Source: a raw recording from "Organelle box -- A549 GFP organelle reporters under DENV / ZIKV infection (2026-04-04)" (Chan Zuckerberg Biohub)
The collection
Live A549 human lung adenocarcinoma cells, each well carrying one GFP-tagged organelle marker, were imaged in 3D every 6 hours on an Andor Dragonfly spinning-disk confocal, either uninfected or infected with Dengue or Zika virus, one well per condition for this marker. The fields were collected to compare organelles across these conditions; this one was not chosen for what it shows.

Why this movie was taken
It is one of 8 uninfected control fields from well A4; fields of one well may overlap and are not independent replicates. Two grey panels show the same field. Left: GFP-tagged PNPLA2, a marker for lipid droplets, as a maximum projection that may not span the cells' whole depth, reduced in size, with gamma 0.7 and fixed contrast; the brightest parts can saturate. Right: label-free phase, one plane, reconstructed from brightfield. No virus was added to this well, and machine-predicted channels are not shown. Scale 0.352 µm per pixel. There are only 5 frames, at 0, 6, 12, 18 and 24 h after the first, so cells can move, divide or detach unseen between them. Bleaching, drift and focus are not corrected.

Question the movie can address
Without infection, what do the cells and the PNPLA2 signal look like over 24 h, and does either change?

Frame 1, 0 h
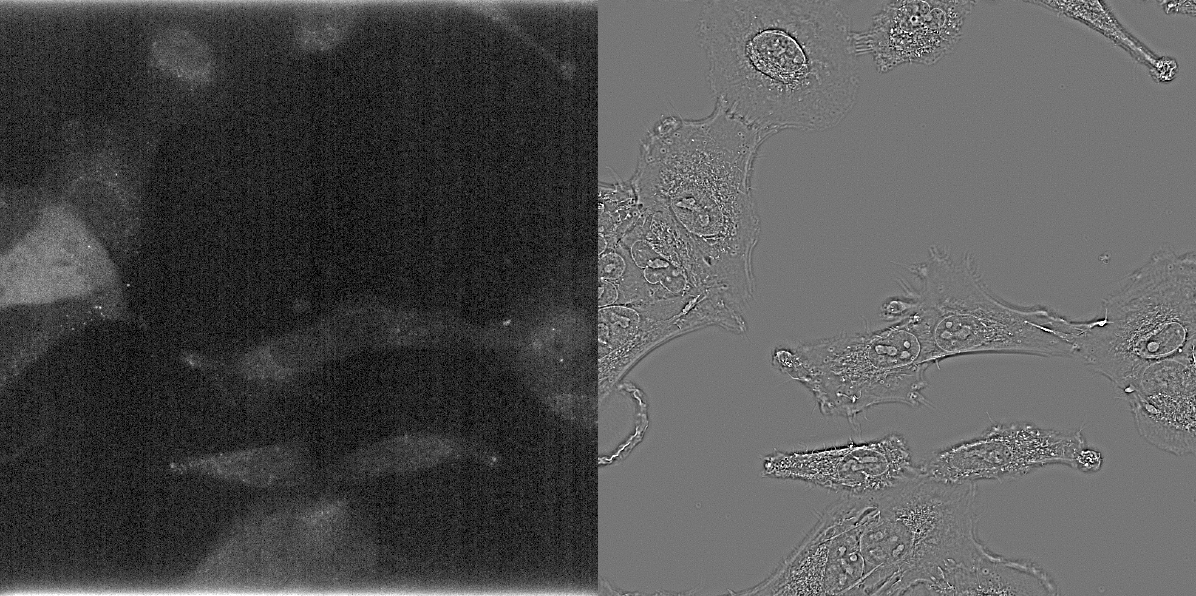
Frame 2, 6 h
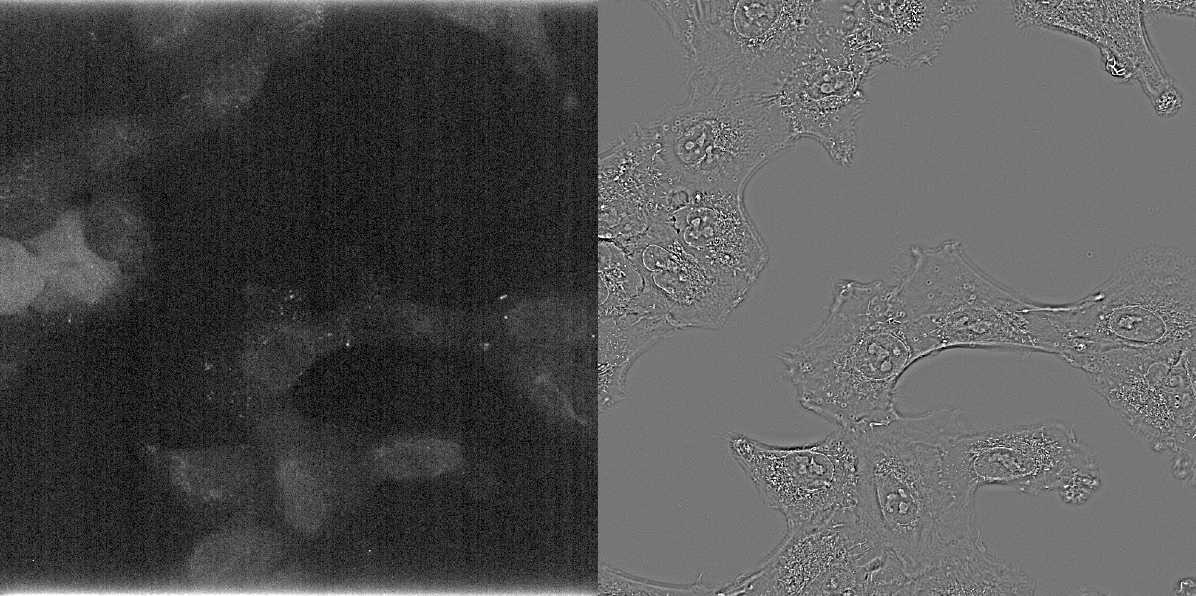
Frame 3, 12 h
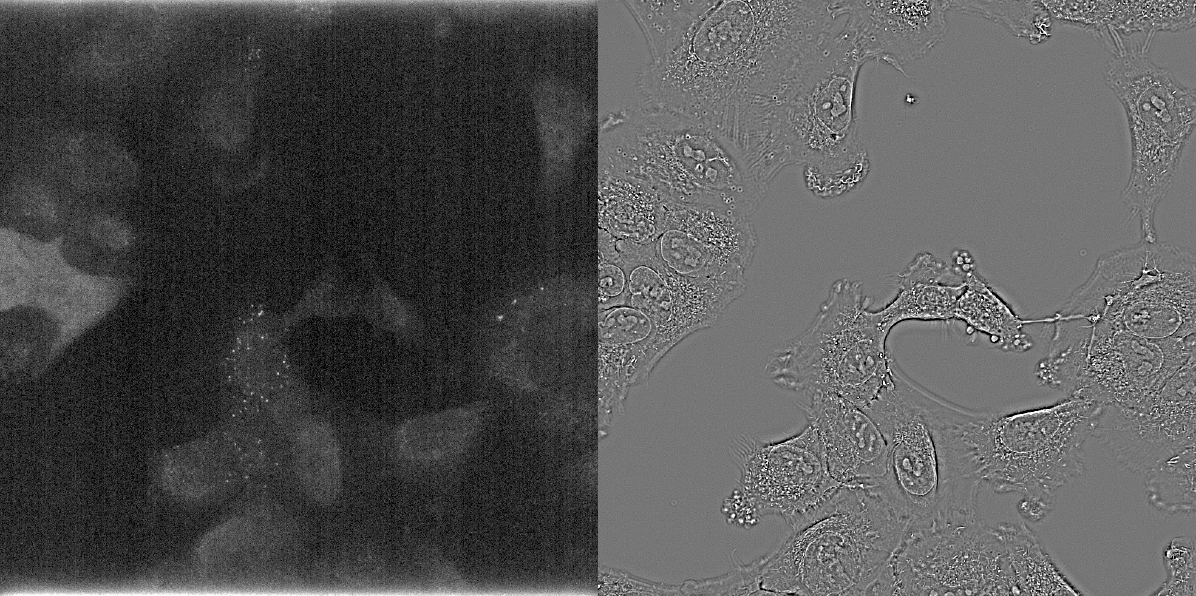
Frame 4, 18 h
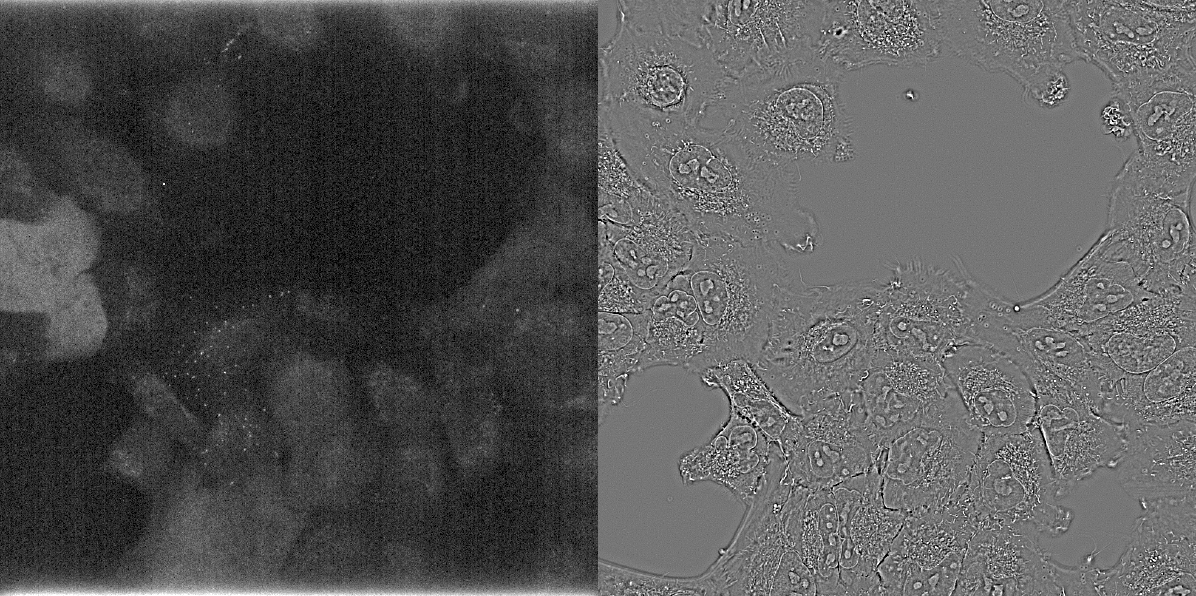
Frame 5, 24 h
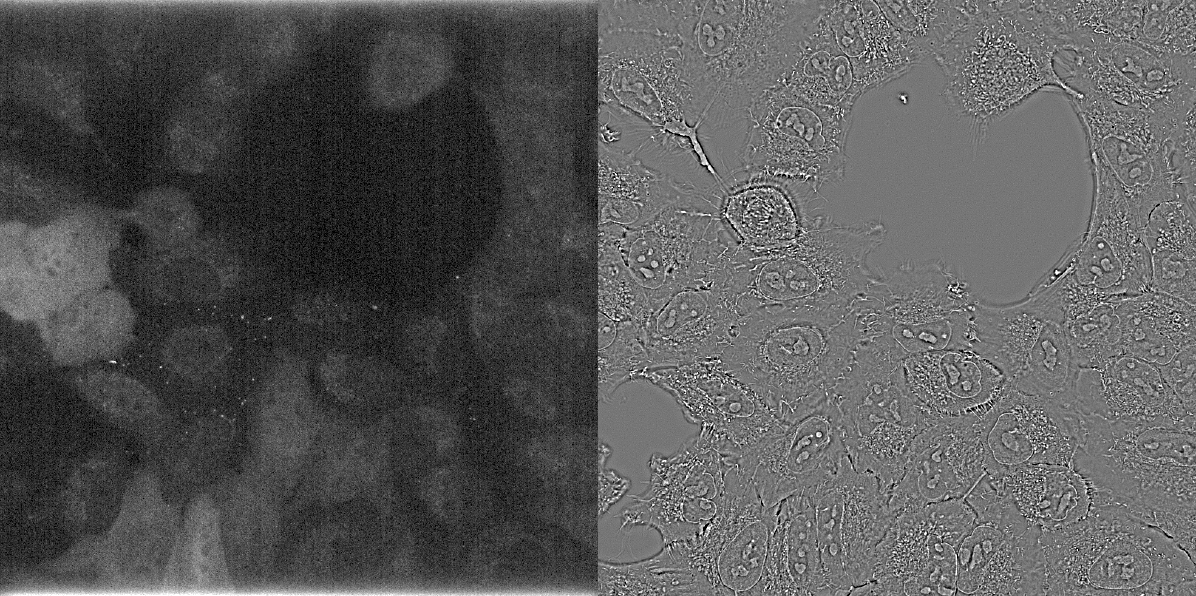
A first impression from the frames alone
PNPLA2 puncta move from around the nucleus to the cell periphery. Frames: at 12 h the sharp puncta in the upper of the two cells ring and overlie the nuclear region. At 18 h they are strewn through the spread cytoplasm. At 24 h the area around an oval nucleus in the same neighbourhood is nearly free of puncta, and those left lie in short files farther out, apparently near cell margins. Earlier notes recorded fewer and more dispersed puncta, but not this outward sorting with a cleared centre. Established: lipid droplets and vesicles can move along microtubules, and droplet position can change with metabolic state. Inference: lipase-coated particles may be carried outward, or central droplets may be consumed first. Passive dilution should thin them evenly rather than clear the centre. Cell identity across the 6 h gaps is assumed.

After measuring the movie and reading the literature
Lipase dots cluster, then spread out again
In one of two uninfected lung cancer cells measured, dots of a fat-digesting enzyme lay close to the nucleus at 12 hours, when the cell was drawn in, but were spread about evenly both before (6 hours) and after (24 hours), so they did not make a one-way trip to the cell edge.

The first reader saw PNPLA2 puncta in two adjoining cells move from around the nucleus at 12 h to the periphery by 24 h. Only 1 of the 2 cells shows a shift, and neither shows outward sorting. The lower cell, roughly outlined because neighbours overlap it, gave ranks of 0.63, 0.48 and 0.56, where 0.5 is an even spread. Tests of cause, such as time series in minutes, z-stacks, a lipid dye or microtubule loss, cannot be run here.

The puncta are real: 44, 54 and 35 in the field at 12, 18 and 24 h, against 0, 0 and 3 in the inverted image. In the upper cell their mean rank was 0.53, 0.27, 0.41 and 0.52 at 6, 12, 18 and 24 h. The 12 versus 24 h difference held in 9 of 9 settings and in 97–100% of redrawn outlines. The earlier 6 to 12 h gathering held in 6 of 6 settings but in only 64% of redrawn outlines at the stricter threshold. A less powerful ratio measure supported neither step clearly.

So the sequence is spread, gathered, spread again; the reader's window began at the gathered frame. At 24 h the rank is even, with 5 puncta near the margin against 4.2 expected. The bare rim around the nucleus is 1 punctum against 3.7 expected, too few to rely on, and dim puncta there are harder to detect at 6 and 24 h than at 12 h. Planes left out of the projection could add to this.

The best reading is cell shape, at about 65% and inferred from one contraction. Outlined area fell from 1682 to 1156 µm² between 6 and 12 h, then rose to 1694. Puncta scattered in proportion to diffuse GFP, a proxy for thickness, would give ranks of 0.44, 0.33, 0.45 and 0.46; at the stricter threshold all four frames agree with this. Against it, 12 h puncta lay further in than phase granules (p=0.01–0.05) and, at the looser threshold only, than the GFP proxy (p=0.04). Area also fell at 24 h without clustering. Transport, central loss and overlapping cells remain possible.

None of 3 other uninfected fields gave a clear repeat, and a cell in field 8 tended the opposite way. Infected fields were not scored by cell.

The record has no paper and does not discuss position. The nearest paper opened reports droplet dispersion in starving Vero cells. What is left as new is one unperturbed A549 cell whose puncta gathered and spread again.

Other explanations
1. Active outward transport, as in starvation dispersion: about 12%. For: the 12 versus 24 h shift; such transport is known. Against: already spread at 6 h, even and not outward-biased at 24 h, absent from the lower cell. Untested: motion between frames, microtubule dependence. Spreading may itself use transport.
2. Selective loss of central puncta: about 8%. For: inner third 11 to 3 from 18 to 24 h. Against: middle and outer thirds also fall, 11 to 7 and 6 to 3; numbers too small to separate from even loss.
3. Wrong cell or overlapping lamellae: about 10%. For: cells overlap at 18–24 h and many 24 h puncta lie near shared margins. Against: nuclei match by position and broadly by nucleolar pattern, which is inferred.
4. Projection, focus or detection: about 5%. Planted spots near the nucleus were recovered at 58–62% (medium) and 98–100% (bright) in all four frames, but dim ones at 9, 27, 19 and 10% at 6, 12, 18 and 24 h, so dim central puncta may be missed at 6 and 24 h, the two spread frames. A projection that omits planes could hide central puncta or flatten puncta above the nucleus onto it; this cannot be tested here.

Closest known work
Nearest: PMC4446796 (opened, passages read). Droplets cluster near the nucleus in fatty-acid-loaded Vero cells and disperse on detyrosinated microtubules after fatty acid removal, more so without glucose. Same: a perinuclear to dispersed change measured by distance. Differs: lipid loading and starvation, many cells, identified droplets. Left as new here: only a spread, gathered, spread sequence of PNPLA2 puncta in 1 unperturbed A549 cell.
PMC6468040 (opened): AMPK and PLIN3 in droplet dispersion, varying between cell lines; not A549.
PMC13539429 (opened): polarised droplets across Drosophila border-cell clusters; polarity across a cluster, not within a cell.
PMC11721518 (opened): GFP-ATGL on droplets in starved U2OS cells; no outward redistribution in the passages read.
PMC4988446 (opened): yeast, distant. PMC6374470 (opened): lysosome repositioning and droplet turnover, distant.
PMC7184029, PMC7173978, PMC3692517 (not opened, search result text only): spastin or perilipin control of droplet dispersion.

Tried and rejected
Ratio-normalised distance: underpowered and not supportive; area rank used instead, at three thresholds and three tolerances, then with redrawn outlines. Noise: rejected by the inverted image. Uneven detection near the nucleus: rejected for medium and bright spots, not for dim ones. Lower cell: scored with a rough outline, no shift. Other fields: no clear repeat. Whole-field counts: no simple infection trend.

